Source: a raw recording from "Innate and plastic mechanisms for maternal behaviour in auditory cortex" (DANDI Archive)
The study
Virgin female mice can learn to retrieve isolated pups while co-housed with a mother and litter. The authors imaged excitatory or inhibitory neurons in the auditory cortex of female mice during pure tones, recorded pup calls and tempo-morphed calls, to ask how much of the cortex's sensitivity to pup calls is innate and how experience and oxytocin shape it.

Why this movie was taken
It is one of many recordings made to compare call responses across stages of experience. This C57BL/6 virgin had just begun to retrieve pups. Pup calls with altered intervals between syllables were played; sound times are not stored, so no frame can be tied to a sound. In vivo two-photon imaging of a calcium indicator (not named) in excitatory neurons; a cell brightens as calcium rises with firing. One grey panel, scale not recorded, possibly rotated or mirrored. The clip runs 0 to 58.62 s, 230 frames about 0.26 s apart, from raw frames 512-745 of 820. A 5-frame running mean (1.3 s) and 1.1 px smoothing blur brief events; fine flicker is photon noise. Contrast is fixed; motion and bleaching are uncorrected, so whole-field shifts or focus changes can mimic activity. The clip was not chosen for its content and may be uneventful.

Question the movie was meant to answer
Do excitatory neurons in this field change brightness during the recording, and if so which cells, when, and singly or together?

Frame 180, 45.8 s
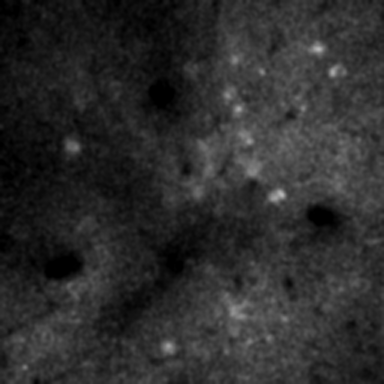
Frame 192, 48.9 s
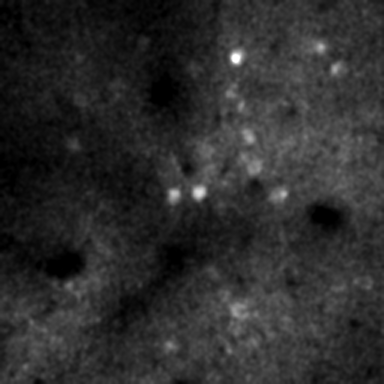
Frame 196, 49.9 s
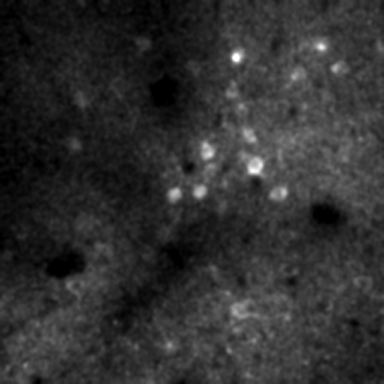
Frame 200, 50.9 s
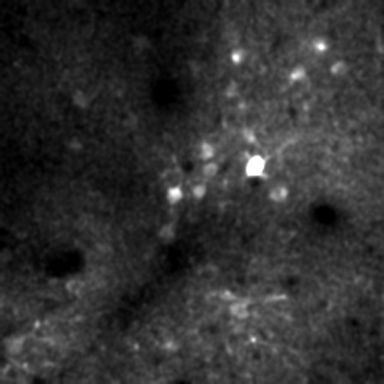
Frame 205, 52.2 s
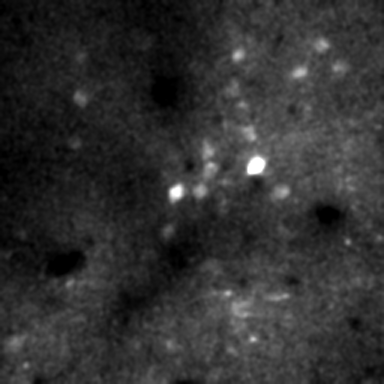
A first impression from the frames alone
The largest episode recruits cells in sequence across the field over about 5 s. Seen: the pair rises first (46.8-47.4 s), the upper neuron by 48.4 s, the cluster and third upper right soma at 49-50 s. By about 50.9-51.7 s the lower processes, a soma-like body with fine dots in the lower left corner, and a left-region soma are also brighter. The lower left body is not in the notes. Inference: this is much slower than a single synaptic volley, so it could be successive sounds recruiting different cells, rising arousal, or slow recurrent build-up. It is not a smooth wave, because distant cells rise between near ones. Focus changes from about 49.5 s could exaggerate the late, weak members.

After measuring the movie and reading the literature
Staggered cell firing, perhaps two adjoining bursts
In a mouse listening to pup calls, brain cells really did light up at different moments over about four seconds, with three starting early and most following later, but this one episode cannot tell us whether it was two separate bursts or one gradual build-up, and the order was not seen again in two other recordings of the same cells.

Neither the cause nor the number of events can be settled: sound times and behaviour are missing, and the test for two separate events came out ambiguous.

The staggering itself is real. Of 14 named cells and processes, all brighten, though the left soma is weak. Three start at frames 185-189 (the vessel pair, then the upper neuron) and eleven at 194-201, about 4 s in all. Automatically chosen regions give the same picture. Identical onsets injected into quiet traces returned spreads of only 1.6-3.2 frames, so the running mean, spatial smoothing and fit cannot produce the early-late separation. They do hide most of the order within the late group. The excerpt begins and ends outside the episode; the excerpting did not create it.

I prefer two adjoining bursts, at about even odds. One cell of the pair rises twice, at 186.0 and 198.6, the second time with the late group. Against this, one edge body starts at 193.0, and a gap this long is not unusual for a smooth build-up (p 0.15-0.36). Trios of onsets also occur in 10 of 140 background windows, so the early trio may be ordinary.

The late burst is not chance: 11 onsets within five frames against a 95% null of 7. It is the third of three peaks about 40 frames apart, and the recording lengths are compatible with 40-frame trials. Yet correction for the periods scanned gives p 0.39, and 0 of 5 other movies show the spacing. A call response is therefore possible, not shown.

Focus change does not explain the late members at frames 197-202, where static structure is as well matched as in quiet frames. At 204-208 it is worse and movement is largest. Movement begins near frame 188, so arousal remains open, though the best correlation places motion after activity.

A planar wave is not supported (p 0.40). Distance tests are mixed: p 0.045 for all members, 0.13 for cell bodies, and 0.023 for late members, post hoc. The pair-first order recurs in 0 of 2 other recordings of this field. Tight onset clusters are common, in 4 of 5 other movies, including the one pup-naive mouse; slow ones exceed chance in 1 of 5.

The nearest paper opened, PMC9534770, reports brief population events with distinct ongoing and evoked members. What is left as new is a single staggered episode of unknown cause. The source paper could not be opened; the record does not mention recruitment order. Real, but ordinary.

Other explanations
(a) One slow recurrent build-up, 20%: not excluded by the gap test; 20-frame clustering exceeds chance (18 vs 13). Against: re-excitation of 1 pair cell, order absent in 2 of 2 other movies of the field.
(b) Arousal or movement recruiting cells, 25% (may overlap others): shift climbs from frame 188 to 2.1 px at 205 and motion correlates with onset (0.36 vs null 0.26). Against: best lag at range edge, motion after activity; 0 of 5 other movies exceed the null at a lag inside the range (NV43 tempo only ties, 0.18 vs 0.18); event 118 has little shift. No pupil, whisker or running data.
(c) Successive sounds recruiting different cells, 15%: untestable without sound times.
(d) Focus or motion making the late members, under 5%: rejected for 197-202, open for 204-208.
(e) Chance: the late burst is not chance (11 onsets in 5 frames, null 95% of 7, p<0.001); the early trio adjoining it may be.

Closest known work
PMC9534770 (passages opened), nearest: awake auditory cortex makes brief synchronous population events (327 +/-131 ms; 0.42 Hz without sound), with different ongoing and evoked assemblies. Same: population events with differing members. Differs: 30 Hz, up to 1,200 cells, known sounds; what remains here is one staggered 4 s episode. PMC12685297 (passages opened): repeats of one sound recruit different ensembles; differs in tones with known times. PMC13326863 (passages opened): excitatory cells imaged with spontaneous and sound-evoked movements; relevant to rival (b). PMC10372447 (passages opened): L5 network activity, no sequence seen. PMC8387235 (passages opened): related co-housing study by units and photometry. PMC8057817 (abstract): OFF responses as network dynamics. PMC10499203 (abstract): locomotion and sound ensembles.

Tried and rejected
Travelling wave: plane p 0.40; distance tests mixed. Focus artefact: rejected for frames 197-202 only. One simultaneous event blurred by averaging: rejected. Fixed cell order: 0 of 2 same-field movies. Same order across this movie's events: upper-right soma 1 leads the bright cell near 118 (116.8, 118.4) but not near 196 (196.2, 195.6). Firm 40-frame clock: not established (corrected p 0.39). Firm two-event split: not established against a smooth build-up.

